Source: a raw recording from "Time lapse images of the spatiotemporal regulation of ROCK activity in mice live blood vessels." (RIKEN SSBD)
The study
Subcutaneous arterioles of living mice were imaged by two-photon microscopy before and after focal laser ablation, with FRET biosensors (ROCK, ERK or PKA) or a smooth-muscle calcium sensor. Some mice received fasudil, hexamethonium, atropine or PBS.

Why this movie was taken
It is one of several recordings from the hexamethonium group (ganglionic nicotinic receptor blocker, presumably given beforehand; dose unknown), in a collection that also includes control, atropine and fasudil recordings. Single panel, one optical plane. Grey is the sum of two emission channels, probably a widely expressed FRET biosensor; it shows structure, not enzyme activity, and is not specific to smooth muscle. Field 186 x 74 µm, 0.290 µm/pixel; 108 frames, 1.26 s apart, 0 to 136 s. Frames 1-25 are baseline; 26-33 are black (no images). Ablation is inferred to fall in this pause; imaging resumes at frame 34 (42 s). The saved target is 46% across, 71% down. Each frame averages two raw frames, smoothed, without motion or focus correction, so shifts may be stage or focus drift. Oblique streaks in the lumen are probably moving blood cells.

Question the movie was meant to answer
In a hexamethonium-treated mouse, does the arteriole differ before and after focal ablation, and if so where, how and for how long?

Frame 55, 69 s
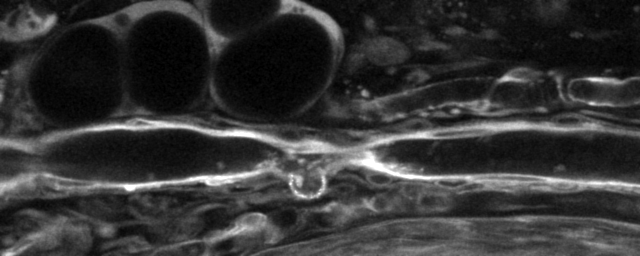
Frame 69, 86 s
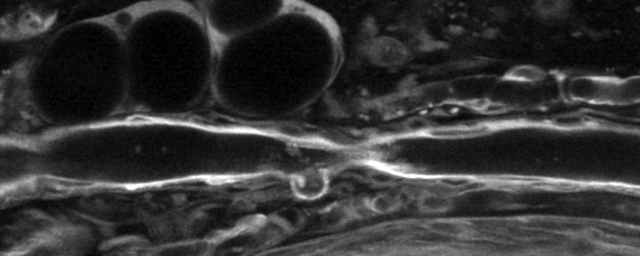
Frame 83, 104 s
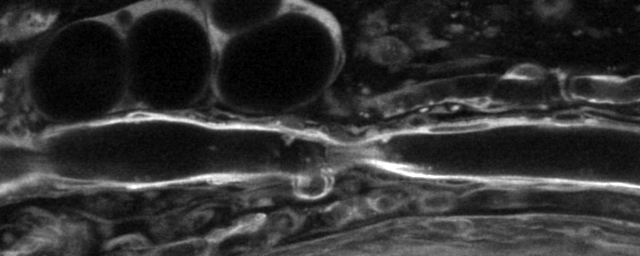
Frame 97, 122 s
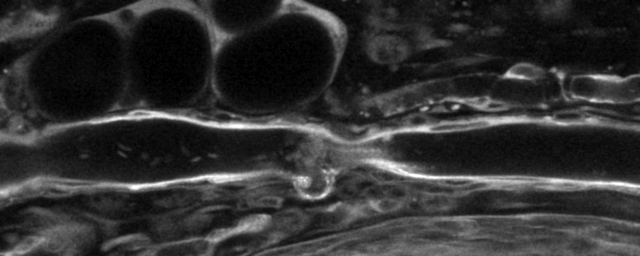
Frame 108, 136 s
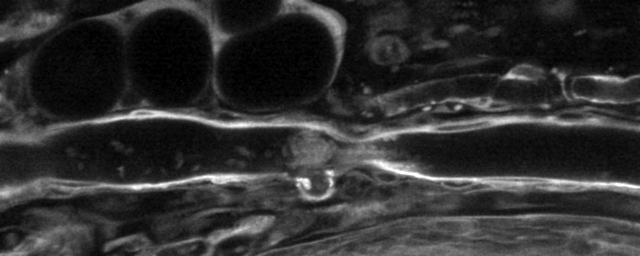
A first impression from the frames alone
The lasting waist sits beside the wound, on one side only. Seen: after the widespread constriction reverses, the lumen reopens across the lesion mouth (78-86 s), but a closed or hazy waist of about 15 µm stays just beyond it until the end. The injured-side wall flanking it remains very bright and thick. The adipocyte-side flank of the same wound has no equivalent. Inference: muscle cells next to the ablated patch may be in sustained contracture from calcium entry or ROCK-held force. The one-sidedness could come from blood carrying injury signals downstream, from unequal damage, or from a folded flap of wall. Simple decay of constriction with distance would predict a waist centred on the lesion.

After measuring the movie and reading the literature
Wounded arteriole stays pinched on one wound side
In one recording, after a laser wound makes a small artery clamp shut and partly relax, a short stretch just past the wound, on the side blood was moving towards, still looks closed, and granular material builds up against it until the wound mouth closes too.

What cannot be tested comes first. One optical plane cannot show whether a channel stays open above or below the waist; summed grey cannot show muscle calcium or ROCK; platelets, pressure and leakage were not measured; and the automatic test for flow direction failed its own positive control. The cause of the waist is therefore open.

The waist itself is seen. About 101-105 s into the recording the dark lumen is 10.1 µm just left of the wound, 8.1 µm at its mouth, zero at +12 and +20 µm, and 7.5 µm at +30 µm. The gap stays closed in this plane to the end at two thresholds. The wall opposite the wound dips by about 6 µm at the waist but is back in place opposite the lesion. Part of that dip is a sideways shift of the right-hand segment; about 4-5 µm remains by interpolation. The bright flank is thicker on the waist side only near 17 µm from the pit and it fades. Averaging and smoothing cannot create a waist that stands still for over 90 s; viewing one plane could exaggerate it.

Two things were missed. Cells left of the wound step rightward towards it in frames 79-82, so the waist lies beyond the wound with respect to this inflow. That inflow may be bleeding into the wound rather than the vessel's original flow. And the mouth does not stay open: granular material grows back over it from about 105 s, like a hemostatic plug, though platelets were not labelled.

The other recordings support this only in part. A short waist with open lumen beyond it occurs in 1 of 6 movies. A late closure biased to the right occurs in 3 of 6 (main, 7c, atropine 4c), but in 7c and atropine it is long. Cells could be tracked in 2 of 6 (main, 7c), and in both the closure lies beyond the wound. Against it, 3b is closed on both sides, 6b around the lesion, and the control reopened; in atropine the left side was tighter at first. Both tracked flows run left to right, so flow and image side are confounded.

The likeliest account, untested, is contraction at the wound edge that outlasts the remote constriction, with the inflow side reopened by pressure. Early reopening of the right compartment shows that upstream pressure alone is not enough. An out-of-plane fold, unequal damage with contracture, and clot packing remain.

The record says nothing of waist position and the paper was not found. The nearest opened work follows plugs in laser-perforated arterioles. Constriction plus plug at a wound is ordinary; only a consistent offset would be new, and it needs blind scoring, known flow and z-stacks.

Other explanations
1. Fold of wall or bend out of plane, leaving an open channel above or below: about 20%. For: hazy waist, intensity about 100-120, as a tangentially cut wall would give; right segment shifted sideways. Against: cells slow on the left and vanish on the right. One plane cannot decide.
2. Sustained contracture of damaged muscle at one lip (calcium or ROCK), from unequal laser damage: about 20%. For: thicker bright flank at 17 µm. Against: the flank fades. Activity cannot be read in summed grey.
3. Platelet or thrombus packing as the main cause: about 15%. For: granular growth over the mouth and the granular mass in 7c. Against: in the main movie the waist precedes that material. It is the likelier cause of the late mouth closure.
4. A vasoconstrictor carried by blood: not separable from the best explanation.
Stage drift as the cause of the offset is rejected: lesion and waist lie in the same frame.

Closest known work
Nearest opened: PMC10771506 (excerpts), laser perforation of mouse cremaster arterioles with intravital imaging of plug growth and clot-flow modelling. Same: laser wound in an arteriole, plug formation under flow. Differs: the passages read treat clot and flow, not residual wall constriction or its side. Left as new: only the position of a lasting narrowing relative to the wound and inflow, seen as a short waist in one vessel.
PMC5802762 (excerpts): engineered bleeding model; platelets displaced against flow during clot contraction; it has no smooth muscle or vasoconstriction.
PMC11406265 (abstract only): brain capillary laser injury, sustained constriction of upstream vessels; different vessel, time scale and side.
PMC9481242 and PMC4188025 (abstracts only): arteriole constriction or calcium without a wound.
No search hit scored waist position against flow; the search covers open PMC titles and abstracts only.

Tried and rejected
Automatic streak-slope flow direction: results differ between two versions and it failed its positive control, so it is not used. In atropine 4c it was ambiguous (halves +0.16 and -0.30; 52% of frames positive), so its flow side is left open.
Dark-lumen width gave spurious 17-28 µm values in 7c, 6b and the control where the run left the vessel; ignored.
Wall-to-wall distance at the waist: lower wall often at the search-window edge; not relied on.
Control neck not counted: both sides were narrow and the upstream wall was cut tangentially, and it reopened.
Processing: averaging two frames and smoothing blur moving cells and may make haze or doubled cells, and fixed display contrast limits brightness near 255. They cannot create a waist standing still for over 90 s. A single plane could make a partly open vessel look closed.

